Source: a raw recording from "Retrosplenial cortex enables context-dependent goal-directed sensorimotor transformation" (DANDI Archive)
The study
Thirsty head-fixed mice learn to lick for water within 1 s of a 3 ms single-whisker deflection, but only during one of two background noises, which alternate every 20 trials; licking after a tone is always rewarded. The authors image the dorsal cortex to ask how context changes activity flow from sensation to movement.

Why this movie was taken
It is one of many recordings, here a control in awake female mouse PB195 with a calcium-insensitive marker, tdTomato (inferred; the file says jRGECO1a). Brightness changes reflect blood, movement or stray light, not calcium. One widefield panel shows left dorsal cortex through the cleared skull: anterior right, lateral up, midline along the bottom. The top right corner is outside the brain and can flicker with movement. Grey shows dF/F minus each pixel's 25th percentile, -3.1% (black) to +4.2% (white), without haemodynamic, motion or bleaching correction. Single cells are not resolved. The clip has 200 frames over 0-29.85 s, each averaging 15 raw frames (about 0.15 s); pixels are 27.8 µm. Background is pink noise (whisker rewarded). Whisker deflections are at 2.9 and 21.9 s and a no-stimulus trial at 12.5 s, none with a lick response; other movements are not listed.

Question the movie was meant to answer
Without a calcium signal, does brightness change across the field, where and when, and is any change related to the trial times?

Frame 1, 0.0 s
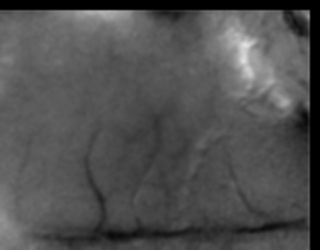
This is the left dorsal cortex of an awake mouse, where neurons, glia and blood vessels share the tissue. In the mouse, a whisker deflection normally excites the whisker sensory areas within tens of milliseconds, then frontal motor areas. Active neurons and astrocytes signal arterioles to dilate, so local blood flow rises over the next second or so; whisking, locomotion and arousal also change blood volume. The marker here, inferred to be tdTomato, cannot report calcium. Haemoglobin absorbs its excitation and emission light, so more blood should dim the tissue. The experiment therefore asks how much blood and movement alone could imitate activity around the trials.

No trial has yet occurred: the first deflection comes at 2.9 s. Most of the cortex sits evenly, slightly below its own low baseline, with no focus in the whisker areas. The superior sagittal sinus along the midline and several veins draining into it stand out darker than their baseline, as fuller vessels or less oxygenated blood would make them. These veins are single dark lines without a light edge, so a sideways shift of the brain is not needed to explain them. Only the branched vessel behind the anterior vein has paired light and dark edges, which could mean a slight shift there or two neighbouring vessels. The bright, jagged patch at the anterolateral brain edge probably reflects movement or stray light. One frame cannot separate these causes.

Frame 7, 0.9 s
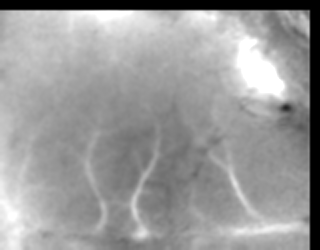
The veins are probably filling with better-oxygenated blood. Deoxyhaemoglobin absorbs red emission more strongly than oxyhaemoglobin, so venous oxygenation can brighten a vessel without calcium. The middle draining vein turns light by about 0.3 s and the anterior one by 0.5 s. The posterior vein loses its dark signal in its upstream branch first and near the midline last, and is light by 0.8 s. The anterior sinus brightens next, and its posterior stretch follows about 0.3 s later, as expected if the sinus flows backward.

This order fits a travelling blood signal. One wavelength cannot exclude veins that simply hold less blood: in other mice, the large draining veins lose haemoglobin early after locomotion starts [PMC11931294]. One branched anterior vessel goes the other way, light to dark along much of its course, perhaps a dilating artery. Much of the parenchyma also brightens, most at the posterior and lateral margins.

No trial has begun, so any trigger was spontaneous, perhaps earlier movement or arousal. The flashing anterolateral edge follows a different time course, so it is likely movement or stray light.

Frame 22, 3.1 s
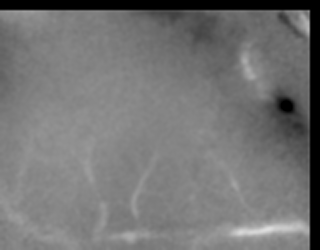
The wave of probably better-oxygenated venous blood reaches its height and is still draining away when the whisker moves. The veins peak at about 1.1 s. By 1.2 s the posterior draining veins and the lagging posterior sinus are light too, completing the expected venous path. The anterior vein has largely faded by 2.4 s, but just before the deflection the middle and posterior veins still keep about two-fifths of their peak contrast, and the anterior sinus most of its own, probably still fed from veins farther forward.

The parenchyma brightens to a peak around 1.2-1.7 s, strongest laterally and posteriorly, then falls steeply by 2.1 s. Less blood in the tissue followed by refilling could do this, but so steep a fall at the margins suggests movement or stray light contributes. The dark, possibly arterial, branch also fades.

The deflection at 2.9 s leaves no focus in the whisker areas at 3.1 s, though a blood response would barely have begun. The anterolateral edge collapses between 2.9 and 3.1 s, perhaps a movement around the stimulus, but it also jumped this fast before any trial.

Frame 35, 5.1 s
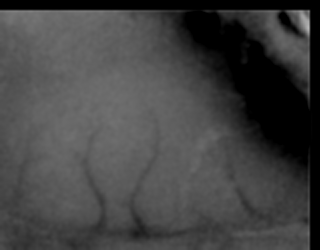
The draining veins now probably carry less oxygenated blood, the reverse of the earlier wave. They are still faintly light at 3.5 s. By 3.8 s they have nearly vanished, and the anterior and middle veins are darkening first. All the main veins are dark by 4.5 s, while the anterior sinus keeps a fading light signal, again lagging its tributaries. The branched anterior vessel again opposes the veins, turning faintly light, as a constricting artery would. Lower inflow with continued oxygen use could explain both, though fuller veins remain possible.

The turn comes within a second of the deflection, but it spans territories, has no whisker-area focus, and continues an existing decline. A spontaneous or arousal-linked swing is more likely than a local sensory response.

The anterolateral margin flips from dark to bright to very dark, too fast for blood, so movement or stray light reaches into neighbouring cortex and perhaps contributes to the general dimming.

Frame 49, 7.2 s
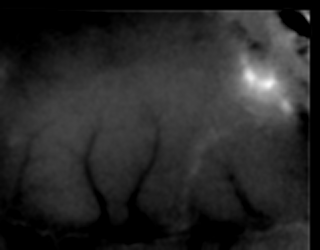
The cortex probably goes through an abrupt body movement that shifts the brain and its venous blood. Between 5.1 and 5.4 s the draining veins switch from dark to light almost together, the posterior one completing its upstream branch by 5.8 s. Meanwhile parenchyma brightens by about 1% in one averaged frame, extremely at the lateral and posterior margins, while the anterolateral edge goes deeply dark and shades the frontal cortex beside it. At 6.2 s the parenchyma dims by about 1.5% and the veins vanish for one averaged frame, return weakly, then all darken between 6.5 and 6.9 s. By 7.2 s the darkness is broadest where they join the posterior sinus, but the anterior sinus still stands out as lighter than its surroundings, so it lags.

Straining or locomotion can change venous pressure, so the veins may have emptied, then refilled; other mice lose haemoglobin from these veins early in locomotion [PMC11931294]. The near-synchronous onset fits an oxygenation wave less well, and one-frame jumps need movement or stray light. The possible artery stays light through both vein states, so it does not simply oppose them.

The surge starts about 2.3 s after the deflection and has no whisker-area focus, so a sensory origin is unlikely. Non-calcium changes here reach several percent.

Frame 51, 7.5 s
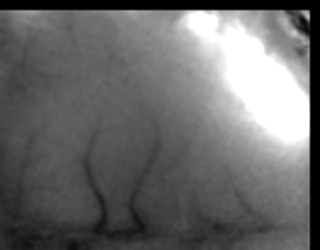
The cortex is probably being moved again: its signal rises everywhere within 0.3 s, whereas arterioles usually need about a second to change tissue blood volume. The lateral and posterior margins recover from deeply dark to near baseline. The anterolateral edge flares beyond the display range, and its glow grades smoothly into frontal cortex, as spilled light would. Without calcium, this could pass for frontal motor activation.

The main draining veins stay dark, so their blood state has not reversed as the tissue did. The posterior vein keeps its full contrast with the tissue beside it, near 0.9%; the anterior vein loses more than half of its own, on the side nearest the flare. The broad darkness where veins join the sinus shrinks just as fast, so much of it was general dimming that pushed the veins below the display floor rather than refilling. The anterior sinus has now turned dark, after the veins. The possible artery's light trace also vanishes, too quickly for constriction or dilation alone.

No trial starts here; the last deflection was 4.6 s ago.

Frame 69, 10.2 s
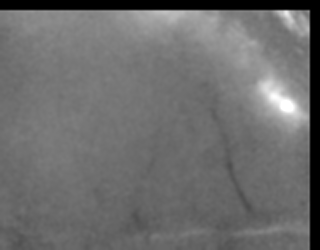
The veins carry a second probable wave of better-oxygenated blood. The anterior vein and the upstream middle vein are light by 8.0 s, while the posterior vein and the sinus are still dark. By 8.4 s the light has reached the sinus at the middle vein's mouth, and the anterior sinus has brightened. The posterior vein loses its darkness, then turns light by 8.9 s. All the veins have faded by 9.8 s, the sinus staying light, and by 10.2 s the anterior vein is dark again with the middle one starting to follow. This staggered, downstream order revives the oxygenation account, since displacement should shift all the vessels together. The anterior vein's contrast loss at 7.5 s, which I linked to the flare, was probably partly this turn beginning.

The parenchyma evens out as the dim lateral margin recovers. The anterolateral edge shrinks, flares at 9.3 s and shrinks again, out of step with the veins.

No trial occurs here, so the wave is probably spontaneous, perhaps vasomotion or arousal-driven.

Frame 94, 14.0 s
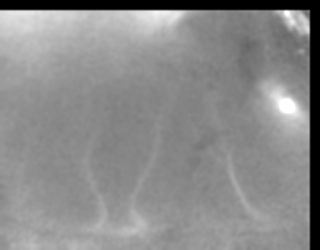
The cortical veins finish their second oxygenation swing and probably enter a third. By 10.8 s the middle vein has followed the anterior one into darkness and the posterior is faintly dark. The sinus keeps a light segment at the middle vein's mouth and just ahead of it; by 11.1 s only its forward part remains, the opposite of what simple backward flow would leave. The veins lose their darkness by 11.4 s, and the anterior one is clearly light by 11.8 s, before the no-stimulus trial.

Within half a second of that trial the parenchyma dims broadly by about 0.6% and the veins all but vanish by 13.0 s. They then return, and all three are light by 14.0 s, when the possible artery beside the anterior vein is dark again. The posterior and middle veins brighten near their mouths before upstream, which fits a travelling wave poorly, so pressure or light changes may contribute. The anterolateral edge flares and collapses repeatedly without matching the veins.

This swing began before the no-stimulus trial, dipped just after it and then strengthened. Spontaneous blood or movement changes could therefore mimic a trial response, even a rapid one, without any whisker deflection.

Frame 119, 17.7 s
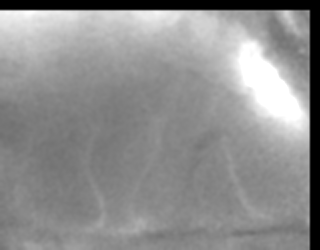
The third venous swing crests, reverses and turns again, probably through blood oxygenation with some movement. The draining veins and parenchyma are brightest at about 14.4-14.8 s. By 15.9 s the veins have nearly vanished, leaving the sinus light at the middle vein's mouth. The middle and anterior veins are dark by 16.5 s, as the anterior sinus darkens, and the posterior one only faintly by 17.1 s. The persistent sinus signal and the posterior lag favour travelling blood more than the synchronous onset at 14.0 s did.

The veins then turn light again one after another: the anterior and posterior from about 17.4 s, while the middle vein is still dark until 17.6 s and only faintly light at 17.7 s. This gradual return over roughly half a second is slower and less synchronous than the abrupt change near 5.4 s, so it looks more like blood than a jolt. The parenchyma brightens with it. The anterior sinus stays dark, so it still lags. The possible artery darkens again, opposing the veins here.

The anterolateral flare grows through both vein states, suggesting a separate source. The crest follows the no-stimulus trial by about 2 s, a plausible haemodynamic delay, yet no whisker moved: timing alone would mislead.

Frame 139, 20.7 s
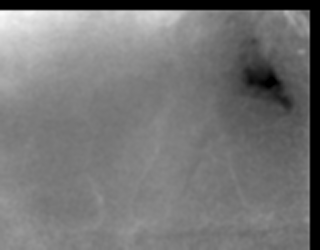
The veins carry a fourth probable wave of better-oxygenated blood, cut short by a likely movement. Their light signal keeps growing until 18.8 s, and the sinus brightens where the posterior and middle veins join it. The anterior sinus loses its darkness only after the veins turn light. This second-long build-up and lag favour blood oxygenation.

At 18.9 s all the veins lose roughly half their signal in one averaged frame, while the posterior parenchyma dims and the anterolateral flare expands; by 19.2 s the middle and anterior veins have almost vanished. Washout alone is unlikely to clear separate veins this fast, so pressure, focus or light probably contributes. The flare and veins change together here, though the flare outlasts them.

At 19.9 s the parenchyma dips and the middle vein turns briefly dark. By 20.3 s the veins are nearly gone and the possible artery's darkness has faded. Thin light traces are back by 20.4 s as the anterolateral edge turns dark, more deeply so at 20.7 s. No trial occurs, so these swings arise spontaneously and leave an uneven baseline before the 21.9 s deflection.

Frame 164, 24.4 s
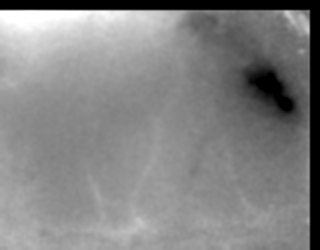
The veins keep a weak, wavering light signal, probably relatively well-oxygenated blood, while light at the brain edge varies faster. The draining veins brighten by about 21.0-21.3 s and have faded by 21.8 s, just before the anterolateral edge flares at 21.9 s. The middle and posterior veins are faintly back at 22.2 s while the flare persists, are weakest near 23.1 s before a second flare at 23.3 s, and are light again by 24.4 s as the edge goes deeply dark. Vein and edge changes therefore do not move in step from moment to moment, which favours separate sources. The sinus stays light at the middle vein's mouth throughout, so oxygenation may persist beneath the faster swings.

The flare at 21.9 s coincides with the deflection, but another comes 1.4 s later, and equally fast ones came without a trial. The whisker areas develop no focus. Lateral parenchyma brightens broadly by 24.4 s, strongest at the margin, whereas a local rise in blood volume should dim it. In the 2 s after the deflection the veins barely change, and by 24.4 s they only regain the level they had before it, so no sensory link is evident.

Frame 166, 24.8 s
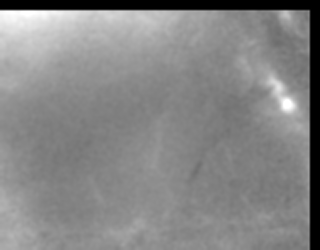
The cortex is probably shifted by another quick movement just as the light venous signal falls. The anterolateral edge flips from deeply dark to bright by 24.6 s, a swing of several percent in one or two averaged frames and far too fast for blood, while the middle vein is still clearly light. By 24.8 s the edge has brightened further and all three draining veins have faded to thin traces.

The sinus at the middle vein's mouth weakens with them, without its usual lag. Blood washing out downstream should clear the veins first, so brief displacement or a change in venous pressure fits better here, and the persistent oxygenation I proposed there is less secure. The possible artery becomes darker and sharper, which dilation could explain, though a shift in position or focus could too.

The parenchyma dims slightly, but the lateral margin stays bright. Nearly 3 s after the deflection, the whisker areas still show no focus.

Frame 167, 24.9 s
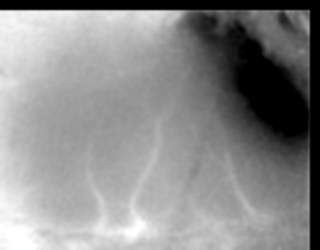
The cortex is almost certainly moved again: within one averaged frame the anterolateral edge falls from a bright flare to below the display floor while most of the parenchyma brightens, strongest at the lateral and posterior margins. Blood volume cannot change this fast, let alone with opposite signs in adjacent tissue. The darkness grades smoothly into frontal cortex, as lost stray light would, and in a calcium recording could pass for frontal suppression.

All three draining veins turn light together by about 0.5%, along with the sinus at the posterior and middle veins' mouths, with no downstream order. The fading at 24.8 s was therefore not washout. Each vein lightens across its whole width without a paired dark edge, so a sideways shift explains little of this; venous pressure, focus or stray light fits better. Well-oxygenated blood may still have remained throughout. The possible artery's dark line weakens and blurs, too quickly for constriction alone.

Three seconds after the deflection, the whisker areas show no focus.

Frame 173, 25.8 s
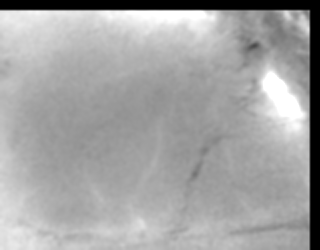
The cortex probably reaches the extreme of the movement and then swings back. The anterolateral darkness deepens across frontal cortex until 25.2 s while the lateral margin saturates, then it recedes and becomes a flare by 25.8 s. Opposite extremes in neighbouring tissue within less than a second fit shifting position and light, not blood flow.

The veins lose their light signal more gradually. The anterior vein fades first and is almost gone by 25.4 s, while the edge is still deeply dark; the posterior and middle veins last longer, partly rebound at 25.6 s and are faint by 25.8 s. This anterior lead resembles earlier washouts, so falling oxygenation probably contributes, though frontal shading and the rebound point to movement too.

The possible artery re-emerges from 25.4 s and sharpens over about 0.4 s. It is again darkest when the edge is bright, as at 24.8 s, so position or focus explains it at least as well as dilation. The anterior sinus also gains a thin dark line. Almost 4 s after the deflection, the whisker areas show no focus.

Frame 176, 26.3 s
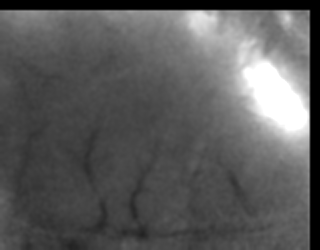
The cortex probably undergoes another abrupt movement, perhaps with a rise in venous pressure that refills its veins. Parenchyma dims almost everywhere by more than 2% within half a second, faster than arterioles usually act, and the lateral margin loses several percent between 25.9 and 26.1 s, which only movement or stray light explains well.

The last light venous traces fade by 25.9 s. The posterior vein darkens first, in segments, at 26.1 s, and by 26.3 s all three draining veins are dark. They darken across their whole width without a paired light edge, so fuller veins, a pressure change or less light fits better than a sideways shift. The usual anterior lead is missing, as at 6.5-6.9 s. The sinus is only slightly darker than the tissue beside it, so it may again be lagging, which leaves room for less oxygenated blood.

The possible artery nearly vanishes at 26.3 s while the anterolateral flare persists, so my link between its darkness and a bright edge does not hold.

Veins also darkened about 4 s after the first deflection and after the no-stimulus trial, so this timing is not specific to whisker input.

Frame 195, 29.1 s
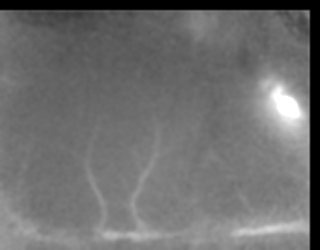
The veins first darken further, then carry a fifth probable wave of better-oxygenated blood. They look darkest at about 26.7 s, while the sinus is darkest at 27.2 s. This sinus lag means that falling oxygenation probably contributed to the darkening along with any movement or pressure change. The lateral margin saturates and then goes dark within half a second, so movement persists.

The middle and anterior veins weaken by 27.2 s and are light by 27.6 s, when the posterior vein is barely light and the sinus still mostly dark. All are light by 28.2 s, with a dark trace where the possible artery runs and a dark patch left in the sinus just behind the middle vein's mouth. By 29.1 s the anterior vein has nearly cleared, while light in the sinus spans the posterior and middle vein mouths, as backward flow would produce.

Movement also preceded the 8.0 s wave, so movement or arousal may raise blood flow. Veins brightened 5-6 s after both deflections, but also after the no-stimulus trial, so whisker input is not required.

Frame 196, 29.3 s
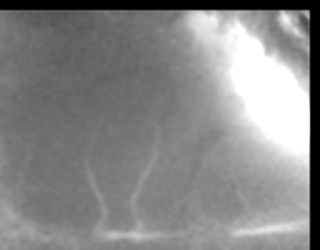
The cortex is probably lit differently by another quick movement, while its venous blood hardly changes. In one or two averaged frames, the anterolateral edge expands from a compact flare into a saturated band, and its glow grades into frontal cortex. A rise of at least several percent this fast is not blood volume, and in a calcium recording it could pass for strong frontal motor activation, perhaps even licking-related.

The posterior and middle veins keep their light downstream stretches, and the sinus stays light at their mouths and anteriorly. The posterior vein loses a little light upstream, consistent with continuing washout, while only a trace of the anterior vein remains. Such steady vessels argue against a large brain shift, so stray light can vary largely on its own, as the loose coupling of edge and veins already suggested. A faint dark line returns along the possible artery, too briefly to call dilation.

No trial starts here, 7.4 s after the last deflection.

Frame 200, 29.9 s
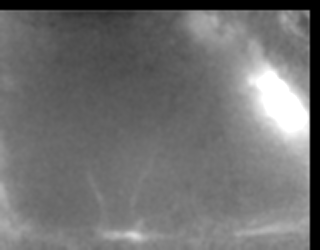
The fifth venous wave is probably washing out while a movement ends. The last trace of the anterior vein is gone by 29.7 s. The posterior and middle veins continue the decline that began near 28.4 s, and their loss between 29.6 and 29.7 s is no larger than earlier steps in it. The sinus between their mouths, by contrast, is now at its brightest for this wave. Fading upstream with growing light downstream fits better-oxygenated blood leaving the veins.

The anterolateral flare peaks at 29.3-29.4 s, then shrinks steadily as the lateral parenchyma darkens, too fast for blood volume alone. The veins were fading before the flare and continue after it, so the two need not share a cause. The possible artery's dark line also disappears.

Across the recording, the veins brightened in five main waves and the edge flared repeatedly, with or without a deflection, and the whisker areas never formed a focus. Uncorrected blood and movement signals of several percent therefore show no consistent tie to the three trials.

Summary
Cortical neurons and astrocytes normally match arteriolar inflow to activity, and blood then drains through surface veins into the midline sinus. With a calcium-insensitive marker, haemoglobin absorption, movement and stray light shape the signal.

The main draining veins start dark (0.0 s). Five light episodes fit better-oxygenated blood best: about 0.3-3.6, 8.0-9.8, 11.4-15.9 (interrupted at 13.0 s), 17.4-20 and 27.5-29.9 s. The anterior and middle veins lead together, the posterior follows by about 0.15 s and the sinus by about 0.5 s; at 29.9 s it is still bright as the veins fade. Other vein changes were nearly synchronous (5.1-5.4, 6.5-6.9, 24.9 and 26.3 s). There the veins mostly changed across their whole width without paired edges, so venous pressure, focus or stray light probably matters more than sideways displacement, which was clearest near 5.3-6.3 s. At 7.2 s the draining veins and posterior sinus are dark while the anterior sinus still lags.

The anterolateral edge swung between bright and deeply dark in as little as one averaged frame, with opposite changes at the lateral margin in its two largest collapses (5.1-6 and 24.9-25.5 s). That is too fast for blood volume, so movement or stray light probably dominates there. Frame to frame, it hardly tracks the veins.

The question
Yes, brightness changes across the field by several percent: in veins and sinus over seconds, and at the anterolateral edge and lateral margin within fractions of a second (7.2, 20.7, 25.8, 29.9 s). The whisker areas never form a focus after either deflection; in whisker S1, a sustained local change above roughly 0.15% in the first 0.6 s should have stood out.

The movie answers "whether, where and when" clearly, but trial relation only partly. Changes start before any trial (0.3-2.7 s) and recur between trials. One to two seconds after the trial times the veins were darker (first deflection), lighter (no-stimulus trial) and little changed (second deflection), and the clearest fast parenchymal change, a 0.6% dip, followed the no-stimulus trial. With two deflections and no movement record, a small evoked response or trial-linked movement cannot be excluded.

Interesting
1. Venous light signals turn first in the anterior and middle veins and last in the sinus. This could show oxygenation travelling along the drainage path, perhaps with vasomotion or arousal. Moderately sure, because some onsets were synchronous, the sinus signal once moved forward (10.7-11.3 s), and veins holding less blood would also look lighter, as happens early in locomotion in other mice [PMC11931294]. Multi-wavelength reflectance imaging, with pupil recording, would separate oxygenation from blood volume.

2. The branched anterior vessel usually opposes the veins: dark at 14.0 s while they were light, faintly light at 7.2 s while they were dark. It could be an artery dilating as venous oxygenation rises, but the two change with almost no delay, they were light together at 5.4-6 s, and focus shifts may explain its sharp dark line at 25.8 s. Low confidence. Two-photon angiography could identify it and measure diameter.

3. Abrupt, probably movement-related changes at 5.1-7.5 and 24.6-26.3 s began just under 3 s before venous waves at 8.0 and 27.5 s. In other mice, arterial blood volume peaks about 3 s after locomotion starts [PMC11931294], so movement or arousal may raise blood flow here too, but two examples could be chance. Low confidence. Aligning many such recordings to video-tracked face and body movements would test it.

